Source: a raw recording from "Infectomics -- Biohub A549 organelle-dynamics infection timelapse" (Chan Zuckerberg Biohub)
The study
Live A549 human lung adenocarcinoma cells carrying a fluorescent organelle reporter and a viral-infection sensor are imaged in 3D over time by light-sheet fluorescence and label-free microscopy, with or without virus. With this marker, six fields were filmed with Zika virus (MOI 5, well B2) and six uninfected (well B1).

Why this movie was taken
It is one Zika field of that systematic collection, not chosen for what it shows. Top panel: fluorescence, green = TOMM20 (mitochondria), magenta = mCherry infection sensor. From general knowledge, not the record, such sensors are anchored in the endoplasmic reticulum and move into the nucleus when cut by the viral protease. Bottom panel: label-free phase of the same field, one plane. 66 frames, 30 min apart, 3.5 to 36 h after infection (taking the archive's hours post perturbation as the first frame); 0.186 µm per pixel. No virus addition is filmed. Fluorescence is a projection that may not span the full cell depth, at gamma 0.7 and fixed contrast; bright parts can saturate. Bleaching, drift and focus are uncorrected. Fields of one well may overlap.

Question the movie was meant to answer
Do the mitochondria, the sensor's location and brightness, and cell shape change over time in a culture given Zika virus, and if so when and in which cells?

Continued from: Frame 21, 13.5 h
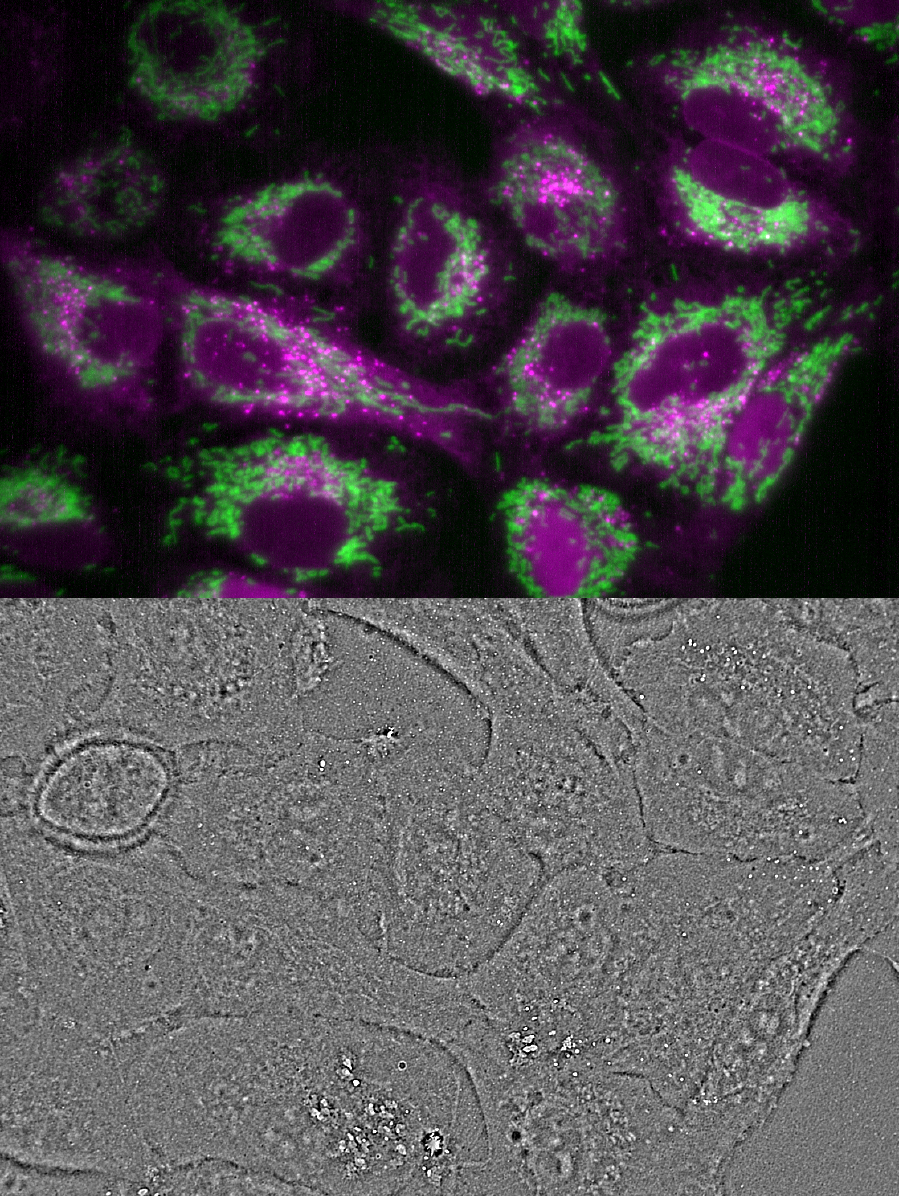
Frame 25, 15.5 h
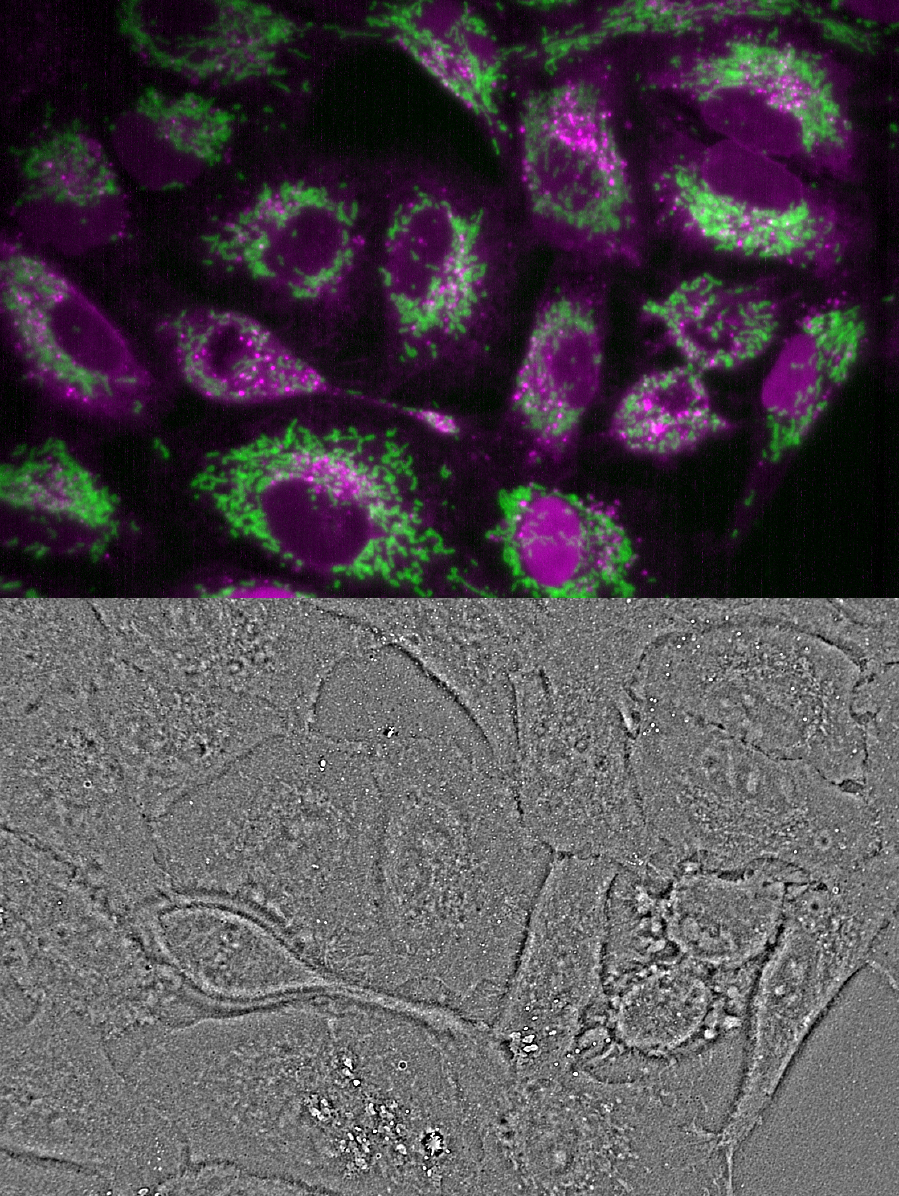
The culture is still cycling, with two more divisions. The far-left round cell has split by 14.0 h, and its daughters re-spread with dim mCherry-filled nuclei by 15.5 h, confirming mitosis. The broad cell beside the lower-right edge cell is flat at 14.5 h. By 15.0 h its TOMM20 network is breaking into short pieces while dark patches appear in its nucleus, probably condensing chromosomes in prophase. By 15.5 h it has become two round, blebbing daughters with fragmented mitochondria. Blebbing often accompanies cytokinesis, though later re-spreading is needed to exclude damage.

The elongated cell stays stretched through 15.0 h, then pulls into a teardrop, leaving organelles in a thin tail. Its nucleus darkens and its mitochondria shorten, as in the 11 h division, so mitotic entry is likely but unproven.

The lower-centre nucleus keeps brightening, by about a quarter since 13.5 h, with only slight further shrinkage. The edge cell's nucleus holds near its 13.5 h level while its cell body narrows. Dim neighbours do not change, so continued sensor cleavage in the lower-centre cell is plausible, with nuclear compaction contributing.

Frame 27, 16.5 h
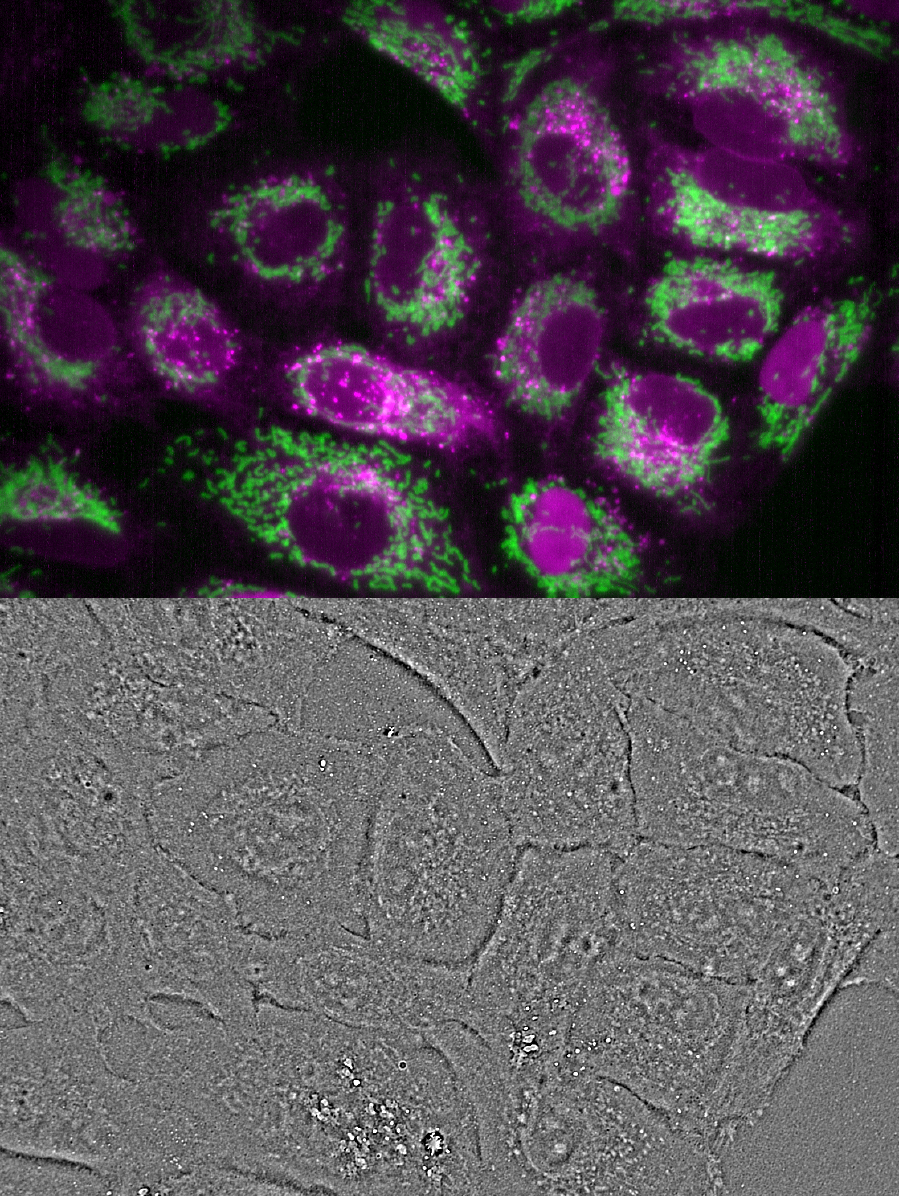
Both suspected divisions are now confirmed, so these cells are still completing mitosis in the Zika-exposed culture at 16.5 h. The teardrop cell has split by 16.0 h into a small round daughter and a longer one that spreads along the former tail, its mitochondria stretched parallel to that axis. By 16.5 h the long daughter has shortened, its nucleus is visible, and it holds much of the diffuse mCherry and many puncta. This is probably unequal inheritance plus a still-thick cell body, rather than cleavage.

The blebbing pair flattens within 30 min and regains mCherry-filled nuclei and tubular networks, which excludes lasting damage and makes the blebs cytokinetic. Its lower daughter gathers puncta beside the nucleus.

The edge cell withdraws its mitochondrial tail and broadens along the bare substrate. Its nucleus and the lower-centre one each gain only about a tenth in this hour, but both continue a climb that began near 10.5-11 h, to two to three times their starting level. The lower-centre cell keeps tubular mitochondria, some crossing over its nucleus. Slow, sustained accumulation is what sensor cleavage should give, though nothing here identifies the protease directly.

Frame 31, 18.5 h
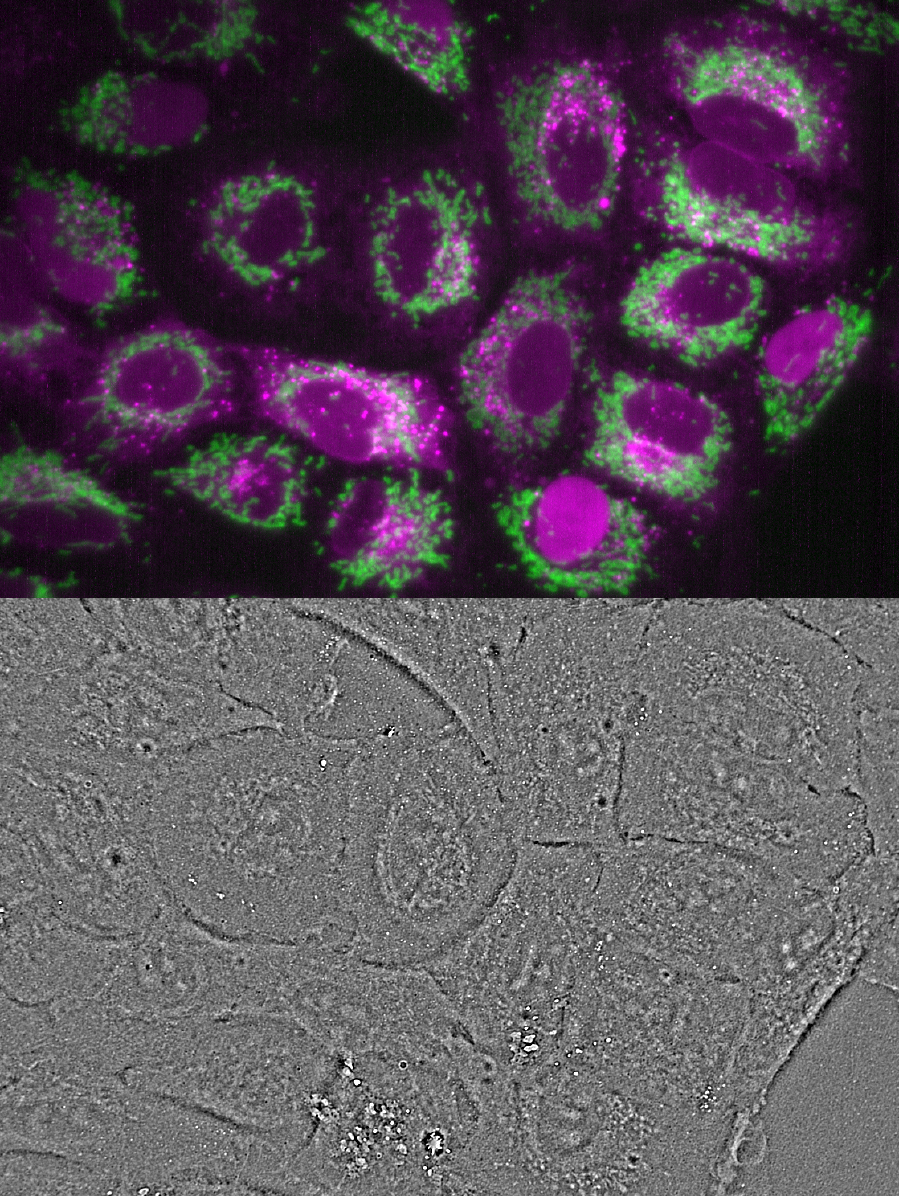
The large-nucleus cell at lower left of centre divides within an hour. It is flat with a continuous network at 17.5 h, rounded at 18.0 h with TOMM20 broken into short pieces around a cleared centre, and two re-spreading daughters by 18.5 h. Both daughters are already rebuilding short tubules and gather puncta near their nuclei.

The earlier unequal daughters keep spreading: the smaller now has a clear nucleus ringed by tubules, while the longer stays rich in diffuse mCherry and puncta.

The lower-centre nucleus gains about 30% since 16.5 h, becoming an even, round disc that does not shrink, as the mitochondria crossing it move to its sides. That makes a real gain of nuclear mCherry more likely than compaction. The edge cell's nucleus rises by about a fifth.

More cells join them. Both daughters of the far-left 14 h division, dim at 16.5 h, brighten: the far-left one more than doubles and the upper-left one rises by about two thirds. The migrating top cell also shows a bright nucleus at the field edge. Cleavage fits, because neighbouring nuclei stay flat. Their networks persist, so the nuclear signal changes before any obvious mitochondrial or shape response.

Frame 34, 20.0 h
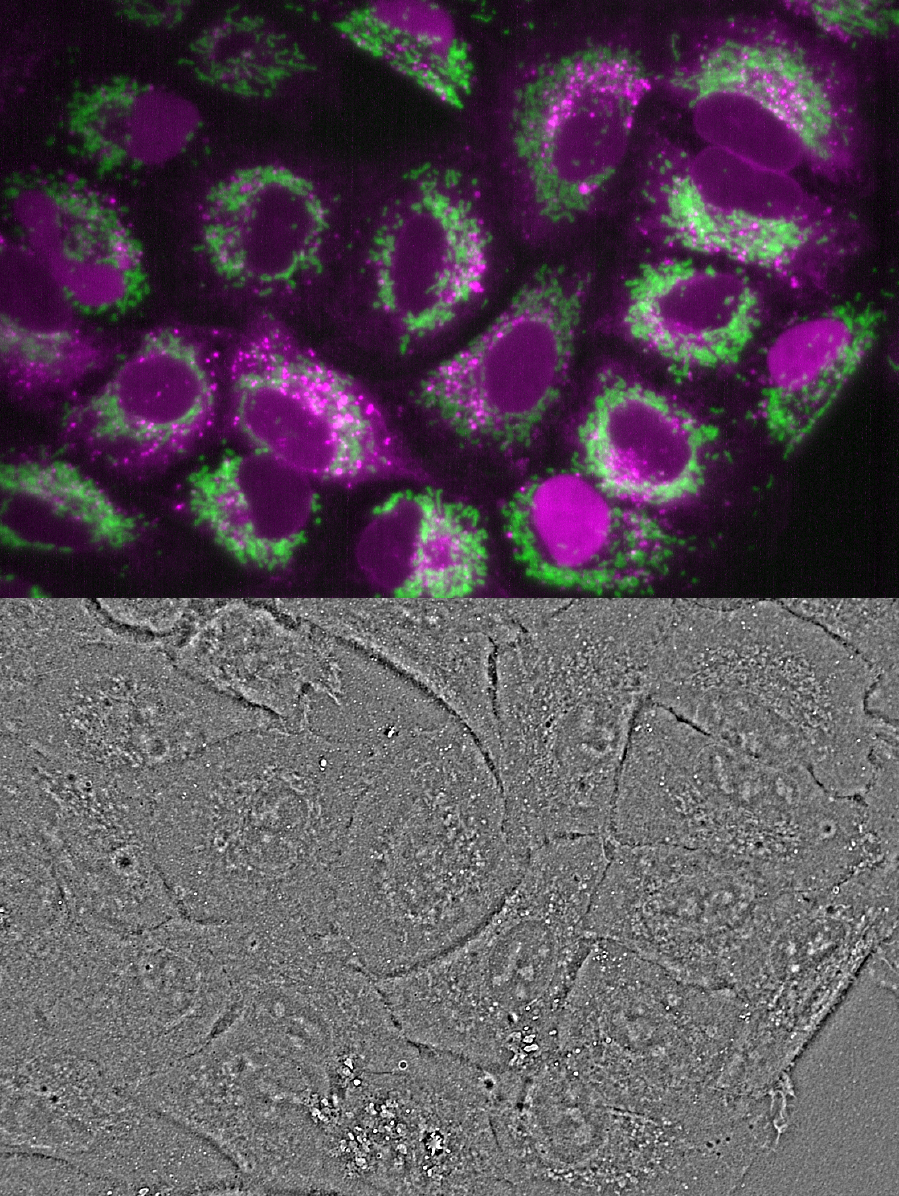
The newest daughters finish rebuilding their interphase layout. At 18.5 h, mitochondria and puncta overlapped their small nuclei, but by 19.5-20.0 h the nuclei have enlarged and face each other, with tubular mitochondria gathered on the outer sides. The lower-right pair had this arrangement at 4 h. The daughter nearer the lower-centre cell keeps its puncta in a hub ringed by mitochondria, probably near the centrosome. Both nuclei refill only to baseline mCherry, so exit from mitosis alone does not produce a bright nucleus.

The lower-centre nucleus stays far brighter than these, with little further rise. Its mitochondria stay tubular and spread around one side. The edge cell's nucleus gains slowly. The far-left and upper-left sisters and the top cell continue to brighten, by about a third or more since 18.5 h. The far-left nucleus also curves around the mitochondria gathered beside it, probably an organelle hub pressing on it.

Near the top, the cell that had migrated along the left side rounds at 19.5 h on retraction fibres, with sparse, short TOMM20 pieces, and re-spreads by 20.0 h with a ruffled margin into the open gap. This is probably mitosis with the second daughter beyond the field edge.

The puncta-rich daughter broadens as its diffuse cytoplasmic mCherry appears to fade, supporting flattening of a thick body rather than cleavage.

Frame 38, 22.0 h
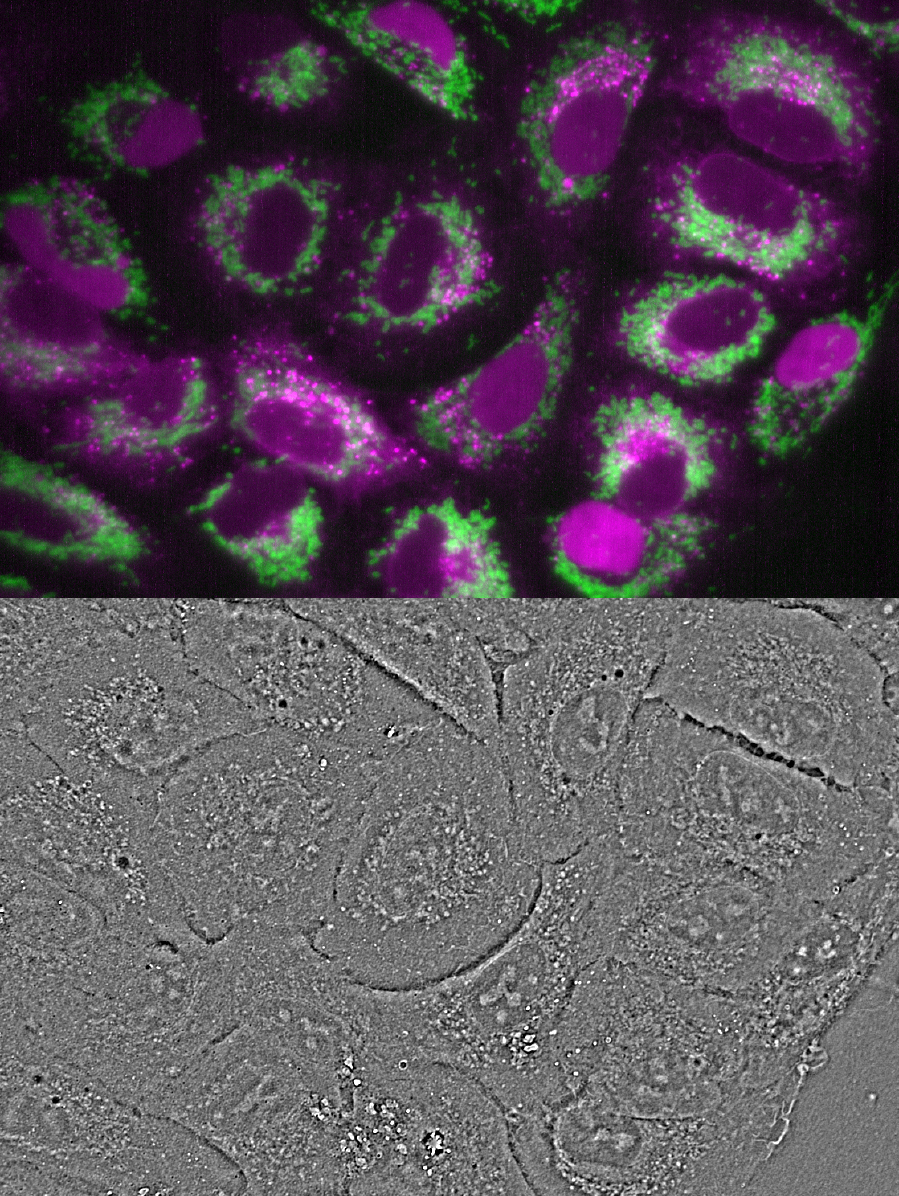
The cells are repositioning their organelles and borders, and none divides in this interval. In the cell above the lower-centre bright-nucleus cell, the mCherry puncta hub swings from below the nucleus (20.0 h), along its side (21.0 h), to above it by 21.5 h. The nucleus is pushed or pulled the opposite way and its outline flattens or indents there. This is probably a turn of the centrosome-organelle hub relative to the nucleus, driven by microtubule motors. Mitochondria follow, still as short tubules, and nuclear mCherry does not rise.

The lower-centre nucleus stays the brightest, with little further gain. Its cell gains a sharp curved border on one side, suggesting a thicker or retracting margin, and its mitochondria remain a network.

A third sister pair begins to brighten. The central wedge-shaped cell, the lower daughter of the 11 h division, narrows and its nucleus gains about a third; its sister above it gains about as much without its nucleus shrinking. Thickening could explain the wedge alone, but not both sisters so easily. The upper-left nucleus rises too, while dim neighbours stay level.

The upper-right daughters' nuclei separate as their shared border darkens, perhaps as the contact loosens. Near the top, the ruffled cell flattens and its network condenses beside a dim nucleus.

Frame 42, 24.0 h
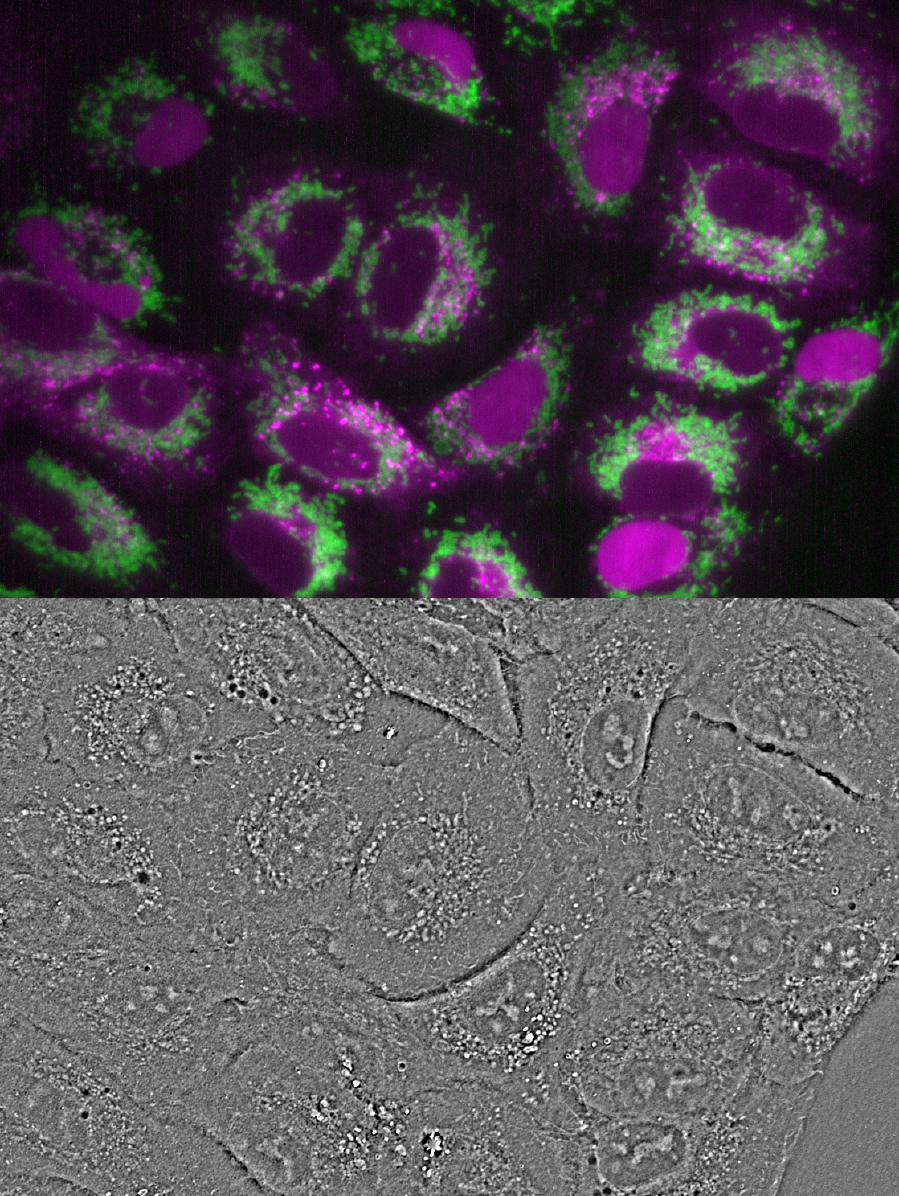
The hub cell above the lower-centre bright-nucleus cell completes its repolarization. By 23.0 h its mCherry puncta and mitochondria cap the far side of the nucleus, which widens and lies flat along the border with its bright neighbour, an arrangement that holds to 24.0 h. Stable placement supports a finished centrosome-organelle turn, probably microtubule-driven, and its nucleus stays dim.

The two central cells' nuclei draw together. The left nucleus shifts off-centre toward its neighbour, leaving most mitochondria behind it, another probable nuclear positioning event. The wedge cell withdraws mitochondria from its upper tip as it shortens; its nuclear mCherry reaches a plateau about twice its 16.5 h level. Its sister, the upper cell, gains about another third with little change in nuclear size, which favours a real increase in nuclear mCherry there. Since 18.5 h TOMM20 around that sister has also fallen by about half, against about a quarter in two dim cells, so its mitochondria may be thinning as the sensor signal rises.

In the puncta-rich cell, diffuse mCherry dims while puncta become larger or more distinct; flattening and lysosomal accumulation could both contribute.

The lower-centre nucleus stays brightest but levels off or dips slightly, with some tubular mitochondria still visible beside it. The edge cell's network compacts while its nucleus remains bright. No cell divides.

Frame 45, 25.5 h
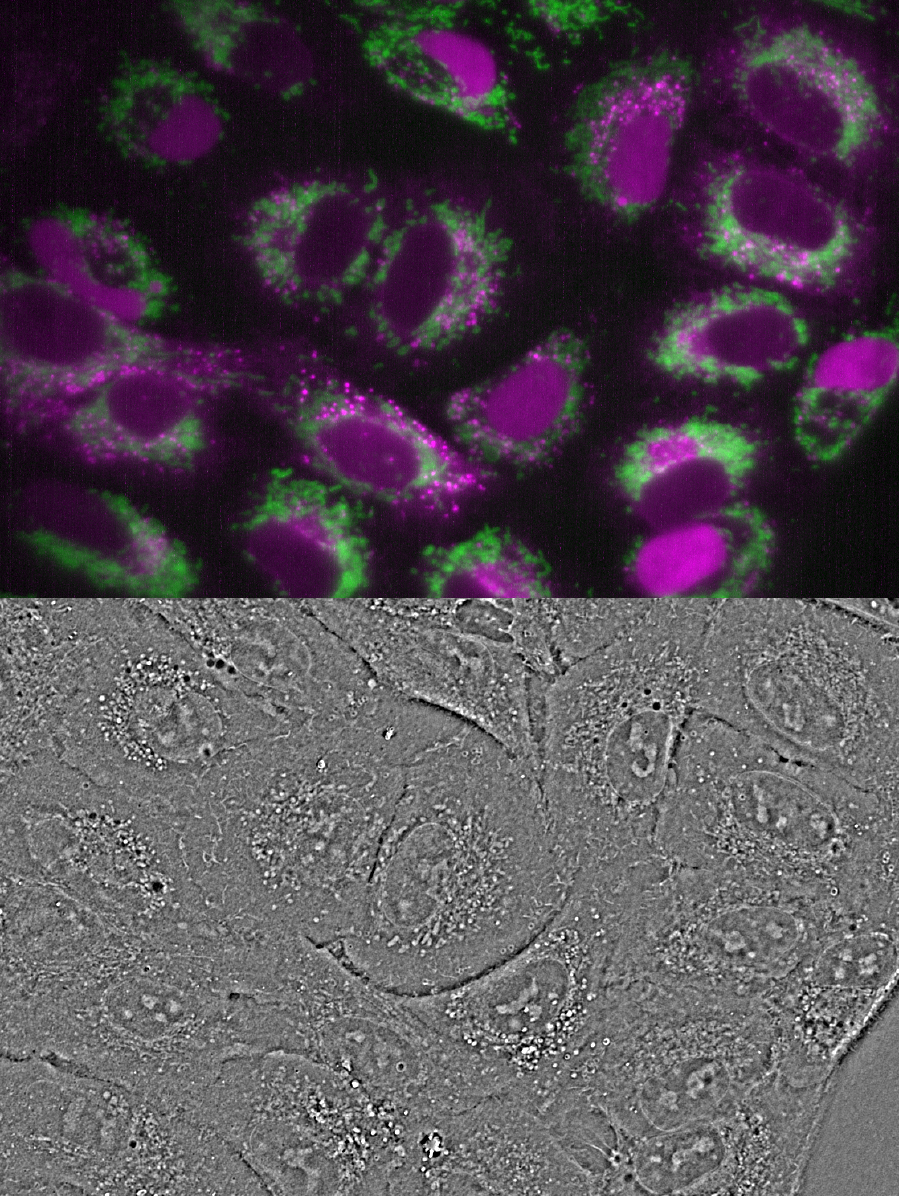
The cells keep turning and shifting their organelles without dividing or dying. In the upper of the upper-right daughters, the nucleus tilts and the mitochondrial cap shifts toward its outer side, probably through microtubule-based repositioning. The thick dark border between these daughters thins at 25.0 h and is still thinner at 25.5 h. The contact may be tightening, but an hour is short and border contrast depends on focus, so it need not mean the cells have resealed.

In the central pair, mitochondria line both sides of the shared border by 25.0 h, and tubules nearly bridge the remaining space by 25.5 h. The networks approach one another, but this does not show exchange between cells.

The puncta-rich cell spreads its mCherry puncta along one flank and toward its narrow end as its mitochondria stay closer to the nucleus. If these are lysosomes, this suggests outward transport. The wedge cell continues to shorten and round, its mitochondria drawn in from the upper tip.

The bright nuclei hold roughly steady. The lower-centre one remains the brightest, without a clear rise, and mitochondria beside it persist; the wedge cell and its sister stay near their 24 h levels. Sensor cleavage remains the likely reading, but no cell yet shows damage.

